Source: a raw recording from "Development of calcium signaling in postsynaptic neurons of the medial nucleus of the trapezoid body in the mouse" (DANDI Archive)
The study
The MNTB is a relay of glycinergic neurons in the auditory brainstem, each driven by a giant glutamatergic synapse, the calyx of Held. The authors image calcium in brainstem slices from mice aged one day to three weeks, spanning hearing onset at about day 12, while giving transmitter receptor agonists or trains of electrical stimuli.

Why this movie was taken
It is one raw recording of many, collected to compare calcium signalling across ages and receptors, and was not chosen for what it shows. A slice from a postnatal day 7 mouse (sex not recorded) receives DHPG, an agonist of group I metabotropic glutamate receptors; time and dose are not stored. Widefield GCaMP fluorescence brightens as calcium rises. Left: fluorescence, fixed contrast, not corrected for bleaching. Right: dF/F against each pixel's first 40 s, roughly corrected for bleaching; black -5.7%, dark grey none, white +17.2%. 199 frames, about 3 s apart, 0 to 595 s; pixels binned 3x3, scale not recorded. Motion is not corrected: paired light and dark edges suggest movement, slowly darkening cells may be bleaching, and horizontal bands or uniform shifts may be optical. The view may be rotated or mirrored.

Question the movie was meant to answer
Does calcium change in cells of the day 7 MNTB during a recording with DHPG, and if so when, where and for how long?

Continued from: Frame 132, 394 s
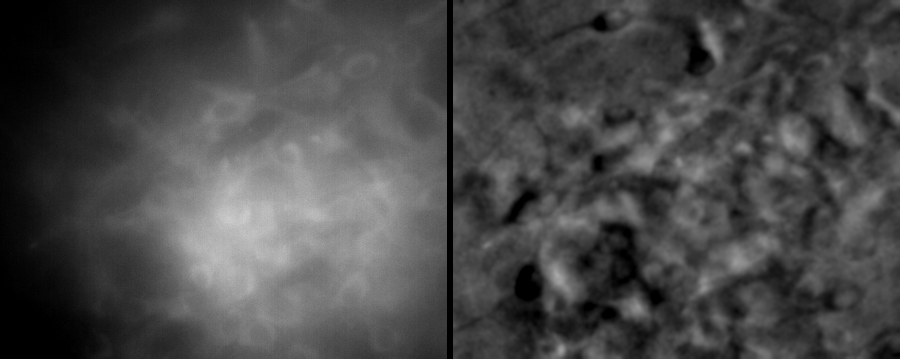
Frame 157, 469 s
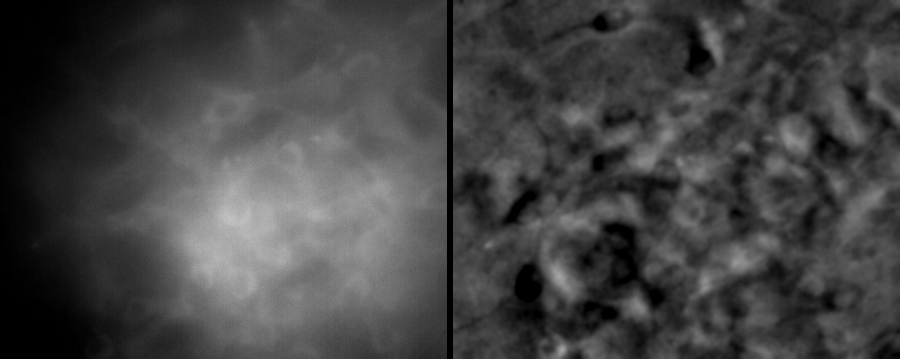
The MNTB cells show no calcium response of their own between 394 and 469 s. dF/F lightens slightly to about 418 s, sinks to about 457 s and partly recovers by 469 s, and somata, fibres and neuropil share each swing. Fluctuating excitation, with some bleaching, fits this better than calcium clearance, which should differ between cells, although a small neuropil decline could be hidden.

The elongated pale area, the ring-shaped soma near it and the dark stripe keep their relative contrast for the full 75 s. A store-release transient should have decayed or oscillated by now, and continued entry would have to stay unusually constant, so a lasting focus offset is now the better reading of these patches.

Slow movement also continues: ring-shaped somata in the core look crisper as one at the far margin softens, and the dark oval beside the forked process lengthens along it. The cells that filled between about 150 and 165 s show no late or repeated response, so each gave a single rise.

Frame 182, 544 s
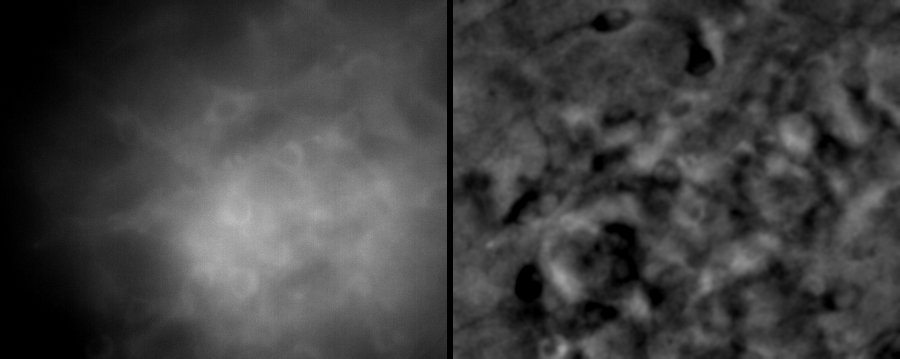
The MNTB cells show no calcium response of their own between 469 and 544 s. dF/F varies by less than one point across the tissue, in brief flickers without a trend, and somata, fibres and neuropil share these small shifts. Fluctuating excitation explains this better than calcium being released and cleared cell by cell, although a weak neuropil change could be hidden.

In the core, the pale arc around the darkened ring-shaped soma, the neighbouring dark oval and the dark stripe all hold their shape and contrast for 75 s. Calcium held up by continued entry would have to be almost perfectly balanced by extrusion to look this constant, so displaced tissue remains the better reading. At the margin, the dark structure at the end of a fine process lengthens slightly, so slow drift has not quite stopped.

No soma oscillates or shows a delayed rise, which leaves the single rise at about 150 to 165 s, decaying over the next minute or so, as the only cellular response.

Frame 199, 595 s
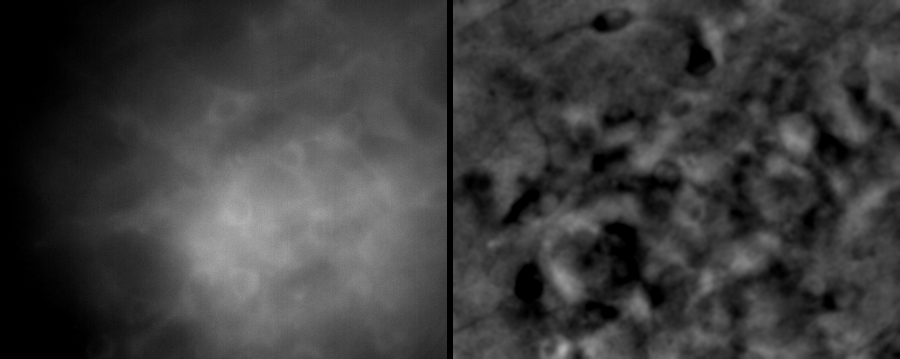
The MNTB cells end the recording without a late or repeated calcium response. From 544 to 595 s the elongated pale area, the ring-shaped soma near it and the dark stripe keep their shape and contrast. dF/F stays close to its starting level until a small drop in the last two frames, shared by somata, fibres and neuropil and too sudden for calcium clearance or bleaching, so it is probably optical. Drift is now slow.

Over the whole recording, scattered cells in and around the nucleus gave one response. They filled within about ten to fifteen seconds of 150 s, peaked between about 160 and 185 s and mostly lost that gain by 225 to 250 s. A single transient fits store release through group I receptors that stops as receptors desensitise or stores run down. The field-wide lift from 132 to 307 s is mostly added light, probably carried by the drug solution, and if so it dates DHPG's arrival shortly before the cells responded.

The round somata with clear nuclei changed little. Weak receptor coupling, poor drug access or low sensor could explain that, so the silence of those cells does not show that day 7 principal neurons lack these receptors.

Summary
MNTB principal neurons at day 7 are acquiring their calyces of Held. DHPG bypasses fast synaptic transmission: through mGluR1 and mGluR5, Gq and IP3 can release stored calcium, and pumps then clear it.

Two signals overlap here. The first is a lift of the whole field, starting at 132 s, near its full height by about 175 s, and falling from 307 s to near its start by about 394 s. It appears first in the sensor-poor margin, crosses cell borders and adds light without changing cell contrast, so it is mostly background light. Other DHPG recordings show similar lifts, so it probably arrives and leaves with the drug solution.

The second is a calcium response in cells. From about 150 s, some eighteen patches, including whole cells and processes, fill above their surroundings; most are half risen by 153–162 s. They peak between about 160 and 185 s, and many lose most of the gain by 225–250 s. Core and oblique band rise with them and decay from about 186 s.

Slow sideways drift and focus change, by about half a soma width overall, leave the lasting dark and pale remnants.

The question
Yes, calcium probably changes. The clearest case is the pale spindle-shaped soma at the margin: it starts at about 150 s, peaks at 159–162 s about 5 to 6 points above its surroundings, and loses half its gain by about 180 s. Cells in the oblique band, around the core and beyond it follow within seconds, and a few patches start only at 165–168 s. Filled shapes, differing onsets and unequal gains argue against movement, added light or stronger excitation. No cell responds before 132 s, and none responds again up to 595 s. The round, ring-shaped somata most like principal neurons change little. DHPG's time is not stored; if the field lift marks the solution, cells respond about 20 s after it arrives and mostly recover before it leaves. Two other day 7 recordings show a field lift without such an obvious burst of filling, so one slice does not establish the rule, and without a blocker the receptor is inferred.

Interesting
1. The strongest responders are spindle-shaped or process-bearing, while round somata with clear nuclei hardly change. Some may be astrocytes; cultured astrocytes raise calcium to DHPG through mGluR5 (PMC10886878). Confidence is low, because focus and sensor level also differ. Cell-specific GCaMP, an astrocyte marker and separate mGluR1 and mGluR5 blockers would test this.

2. Cells recover while the field lift persists. If the lift marks DHPG, the response is transient despite continued agonist, as desensitisation or store depletion would predict. Confidence is moderate for the order of events and low for the mechanism. Imaging the drug solution without tissue, then a second DHPG pulse after different rests, would test both.

3. No spontaneous somatic transients stand out over ten minutes, although the same view reveals the cells' response from 150 s. Without the cochlea, MNTB neurons may be quiet at this age. I am moderately confident that large, long, in-focus events are absent, but brief ones could escape sampling every 3 s. Faster imaging with simultaneous recording of spikes would test this.

